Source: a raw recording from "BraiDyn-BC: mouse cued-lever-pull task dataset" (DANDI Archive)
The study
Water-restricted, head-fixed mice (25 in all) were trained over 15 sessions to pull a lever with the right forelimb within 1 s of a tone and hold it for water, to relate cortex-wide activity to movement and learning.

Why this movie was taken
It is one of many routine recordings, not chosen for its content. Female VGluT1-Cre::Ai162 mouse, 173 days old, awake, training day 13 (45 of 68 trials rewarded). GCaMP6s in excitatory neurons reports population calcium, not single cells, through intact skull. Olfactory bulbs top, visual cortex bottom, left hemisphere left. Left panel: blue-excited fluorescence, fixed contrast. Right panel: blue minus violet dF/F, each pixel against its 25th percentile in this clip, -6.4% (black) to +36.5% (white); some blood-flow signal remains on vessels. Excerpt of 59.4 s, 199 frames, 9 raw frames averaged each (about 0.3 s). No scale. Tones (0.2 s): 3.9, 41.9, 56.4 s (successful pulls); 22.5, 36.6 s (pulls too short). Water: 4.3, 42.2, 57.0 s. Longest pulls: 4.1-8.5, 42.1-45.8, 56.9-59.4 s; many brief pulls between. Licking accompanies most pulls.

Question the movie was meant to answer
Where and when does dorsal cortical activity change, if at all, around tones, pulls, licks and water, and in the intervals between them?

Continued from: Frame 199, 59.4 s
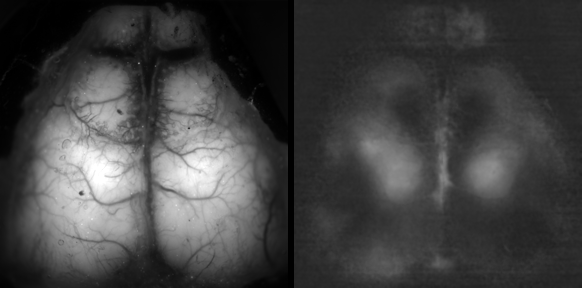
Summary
Excitatory neurons of this awake mouse's dorsal cortex moved through a small set of recurring, mostly bilateral activity patterns, with and without tones. Limb somatosensory cortex dominated all three rewarded holds (4.5–8.4, 42.6–45.8, 57.0–59.4 s) and rose after brief pulls (13.5, 19.5, 24.3, 27.6, 33.0, 53 s), sometimes without one (35.4, 50.4 s). It followed measured body movement (r = 0.75 over 2 s bins), so limb feedback and bracing probably drive it. Medial frontal and barrel cortex rose together at 14.7–15.0, 29.4, 34.2, 36.3 and 41.7 s, a pairing that fits whisking. In a third pattern, medial areas stayed raised while lateral somatosensory cortex fell (18.0, 51.9, 55.8 s). Visual cortex surged on both sides at 2.1, 21.0, 32.1 and 48.6 s, with no pull or lick recorded at that moment.

Transitions could occur within one frame, as at 22.2, 42.0 and 52.2 s. Widespread troughs (3.9, 25.5, 51.6 s) often followed movement or licking, perhaps because sensory drive or arousal fell. They appear in uncorrected fluorescence too, so blood-flow correction did not create them, but GCaMP6s lag and residual blood signal still limit how literally fast falls and deep troughs can be read. Some other GCaMP6 mouse lines show brief epileptiform flashes (PMC5604087); without electrical recording these cannot be excluded for the sharpest bursts.

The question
Partly answered. Activity changed throughout the recording. The clearest task-related change was bilateral limb somatosensory activity during long holds, extending further toward forelimb cortex on the left (6.6, 45.3, 59.4 s); two other sessions of this mouse showed the same hold pattern with a weaker left bias. Pull onset had no fixed pattern: emergence from a trough that predated the tone (3.9–4.5 s), a frontal and lateral burst at 42.0 s, a near-global rise at 56.7 s. Activation had already begun before the tones at 22.5, 36.6, 41.9 and 56.4 s, and no separate tone or water response was clear. At 36.6 s activity fell after the tone, and two of three missed tones in other sessions of this mouse evoked no rise; in the third, activity was already increasing. Intervals were equally structured, and many of their rises surrounded brief uncued pulls with licking. A licking bout without a pull (2.6–2.8 s) accompanied frontal and orofacial activation. Pulling, licking and water overlap and only five trials were seen, so their contributions cannot be fully separated here.

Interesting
1. Activity passed from frontal–barrel to limb cortex at 42.0–44.1 s and around an uncued pull at 52.2–54.3 s. Averaged over eight uncued pulls, medial frontal and barrel cortex peaked near onset and limb cortex 0.6–0.9 s later; limb cortex again peaked about 0.9 s after onset in two other sessions of this mouse. This could reflect movement initiation giving way to feedback and posture. Fairly sure of the order, unsure of the cause. Test: align many bouts to paw and whisker tracking, and block limb afferents.

2. A medial and posterior rise with low limb cortex tended to precede uncued pulls. Limb cortex was lowest 0.6–0.9 s before, while retrosplenial and visual cortex were 3–7% up in the 0.6 s before. The retrosplenial rise recurred in two other sessions, but the visual rise in only one. Self-initiated pulls also follow motor-cortex inhibition in other work (PMC9671502). It could be a quiet state that primes movement, or early uninstructed movement. Moderate confidence in the timing, low in the meaning. Test: record pupil, face video and spikes, and ask whether the state predicts movement onset beyond chance.

3. The olfactory bulbs followed limb cortex by 0.3–0.6 s (peak correlation 0.71). The same lag held in two other sessions and in another mouse at rest without pulls or licks, so effort or reward is not required; sniffing coupled to movement is one explanation. The right-sided bias reversed in one other session, which argues against fixed optics. Low confidence in the cause. Test: measure breathing, and occlude each nostril in turn.

